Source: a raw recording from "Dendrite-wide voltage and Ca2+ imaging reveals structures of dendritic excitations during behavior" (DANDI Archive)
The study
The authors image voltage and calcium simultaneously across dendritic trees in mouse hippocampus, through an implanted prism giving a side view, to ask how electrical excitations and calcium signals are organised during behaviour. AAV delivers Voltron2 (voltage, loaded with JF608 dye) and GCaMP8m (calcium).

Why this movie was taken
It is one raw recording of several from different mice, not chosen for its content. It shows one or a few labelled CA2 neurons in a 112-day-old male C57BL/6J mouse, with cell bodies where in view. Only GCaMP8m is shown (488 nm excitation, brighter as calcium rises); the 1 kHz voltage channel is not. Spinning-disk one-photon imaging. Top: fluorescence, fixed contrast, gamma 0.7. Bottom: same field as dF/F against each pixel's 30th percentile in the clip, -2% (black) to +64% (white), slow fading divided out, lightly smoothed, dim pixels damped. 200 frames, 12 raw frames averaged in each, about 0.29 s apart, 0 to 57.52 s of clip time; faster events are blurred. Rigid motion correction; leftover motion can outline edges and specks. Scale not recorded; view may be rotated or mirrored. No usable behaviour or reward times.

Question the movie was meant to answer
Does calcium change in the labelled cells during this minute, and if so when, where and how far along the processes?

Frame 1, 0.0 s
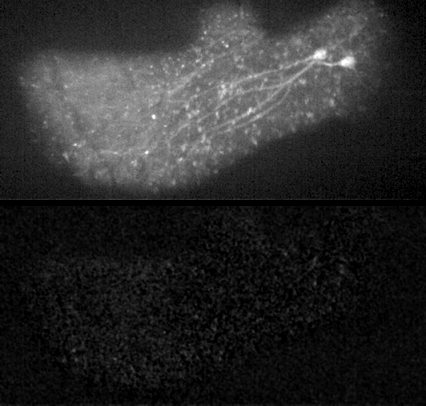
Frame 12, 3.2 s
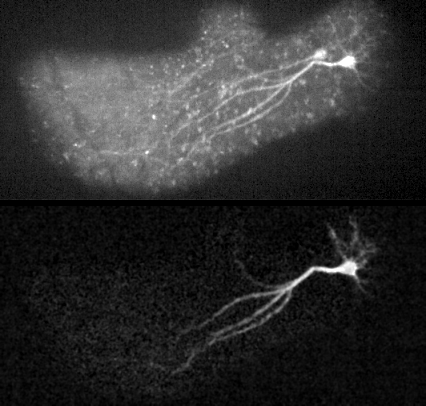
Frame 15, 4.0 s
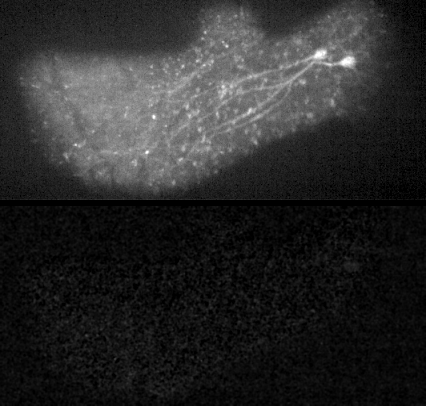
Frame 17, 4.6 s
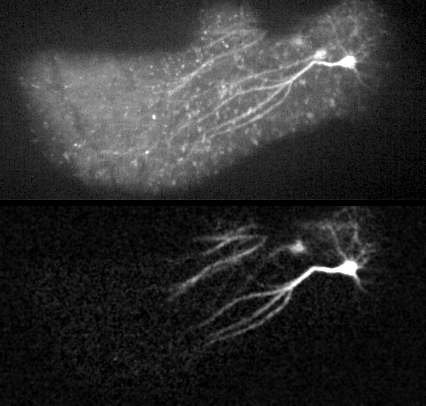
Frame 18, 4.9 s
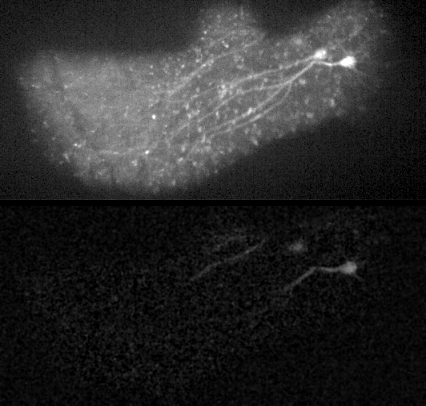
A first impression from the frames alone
A longer discharge with a strong somatic load reaches less far out than a brief earlier one. Seen: at 3.2 s, within one frame of baseline, calcium extends along the daughters into the distal field. At 4.6 s, after two frames of rising signal that saturate soma and trunk, the daughters fade nearer the branch point. Known: in CA1 pyramidal dendrites, later spikes in a train back-propagate less well as sodium channels inactivate. Inference: the 4.3-4.6 s event may be a train whose later spikes fail distally, while the 3.2 s event is a short burst with good invasion or a dendritic component. Alternatively the soma simply accumulates while thin branches clear.

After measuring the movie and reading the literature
One event lit one extra far branch
Of 11 moderate-sized calcium events in one mouse CA2 neuron, only one also lit a single far branch while its sister branch stayed near baseline, so the reported contrast is one odd event on one branch and not evidence that longer, stronger events reach less far.

The deciding data, 1 kHz voltage and 41.5 Hz calcium, are not in this clip, so cause is untested. The first reader saw a brief calcium event at 3.2 s reach further along a CA2 neuron's apical dendrites than a stronger, two-frame event at 4.3-4.6 s, and suggested a spike train whose later spikes fail distally.

The contrast is real but narrow. Proximal stretches of all three daughters carry the same calcium in both events (about 20% dF/F), mid stretches nearly the same, and distal branch A is equal. What differs is the terminal stretch of one daughter, C: 10.1 against 3.5%, quiet SD 0.75, with its continuation D. The linearised fluorescence panel repeats the threefold difference, and 60 same-shaped paths on unlabelled tissue never exceed 1.04 in that frame. The sister branch from the same fork is near baseline in both events, although the same measurement finds it at 15-34% in larger ones.

In 1 of 11 rising frames of moderate size, frame 12, calcium rises again past the fork; the other ten do not show it, whichever of three large events is used for scaling. C exceeds its sister by 8.4, against 5.5 and 2.8 in the next two. A mixture of full and weak invasion within the averaged frame should lift the sister to 0.55-0.82 of C; the observed ratio is 0.17.

Two results cut against this. The regression on proximal amplitude isolates frame 12 only if frame 110 is also left out; in leave-one-out it is within 2 SD. And frames 110-111, which look similar, raise the sister too, so they do not repeat it. This is one event in one cell.

A failing train is not needed. The later event is weak distally from its first frame and sits on the cell's usual curve, and the longest discharge, frames 46-50, reaches furthest. In rec_16245450 the second frame of one event also reaches further: a 1.2-fold proximal rise goes with 1.9- to 5.9-fold rises in four distal stretches. That is tree-wide and does not replicate the one-branch excess.

The best reading is a somatic discharge plus local excitation, or locally favoured invasion, of one terminal branch. Motion is below 0.1 px; an unseen overlapping neurite is not excluded. The nearest paper opened, on CA3 cells, found single-segment events rare; branch-specific failure and CA2 dendritic spikes are documented. The source paper could not be found.

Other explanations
1. Longer train whose later spikes fail distally (first reader), about 15%. For: known in pyramidal dendrites (PMC13050696). Against: frame 16, the first frame, is already weak in C terminal (1.3 at proximal 12.6); proximal and mid branches are about equally loaded; the longest discharge, frames 46-50, reaches furthest (43.2); frame 17 lies on the curve. Spikes within a frame are unresolved, so it is not excluded.
2. Soma accumulates while thin branches clear, about 10%. For: residue from frame 16 adds to 17. Against: it does not give the local rise in frame 12.
3. Averaging, display or motion, about 5%. Twelve raw frames are averaged, so a brief full invasion mixed with a weak event could raise C. Full invasions have E/C of 0.55-0.82; frame 12 has 0.17. The branches are unclipped, the linearised panel agrees, shifts are under 0.1 px.
4. Another neuron's neurite over C in this single-plane view, about 7%. The signal follows C's path and the near cell's arbor runs above it; an unseen process is not excluded.

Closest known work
NEAREST, PMC13475495 (passages read): GCaMP8s in soma and apical dendrites of CA3 cells in navigating mice; mostly global events, distance-dependent decoupling, fast events with high dendrite-to-soma ratio taken as dendritically initiated; single-segment events rarely seen. Same: distal independence on top of somatic coactivity. Differs: CA3. Left as new: one CA2 example with the sister branch as internal comparison.
PMC13050696 (passages read): review of back-propagation variability, including train attenuation, frequency-dependent gain, branch-specific and stochastic failure. Same: covers the reader's mechanism and the invasion alternative. Differs: mainly cortical layer 5 and CA1, evoked spikes.
PMC8979587 (passages read): layer 2/3 spikes fail to raise calcium in some branches but do in sisters. Same: sister contrast. Differs: cortex, fixed branch property, evoked spikes.
PMC4270080 (passages read): CA2 distal inputs drive local dendritic sodium spikes that trigger output. Same: cell type, candidate mechanism. Differs: evoked input, no in vivo branch calcium in the passages read.
PMC6821494 (abstract opening only): most motor-cortex dendritic transients coincide with global events; not opened.

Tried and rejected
A shifted-path control with 3 usable positions was replaced by 60 positions. A first set of traced paths was off-centre and replaced. The claim that frames 110-111 partly repeat the effect was dropped. The '5 SD' curve residual was demoted because it depends on leaving out frame 110. The same-mouse movie is not the same field (correlation 0.03 after alignment). Distal oblique O is higher in frame 17 (2.9 SD), opposite to the reader's claim, but other cells' dendrites are active beside it then, so it is not used.

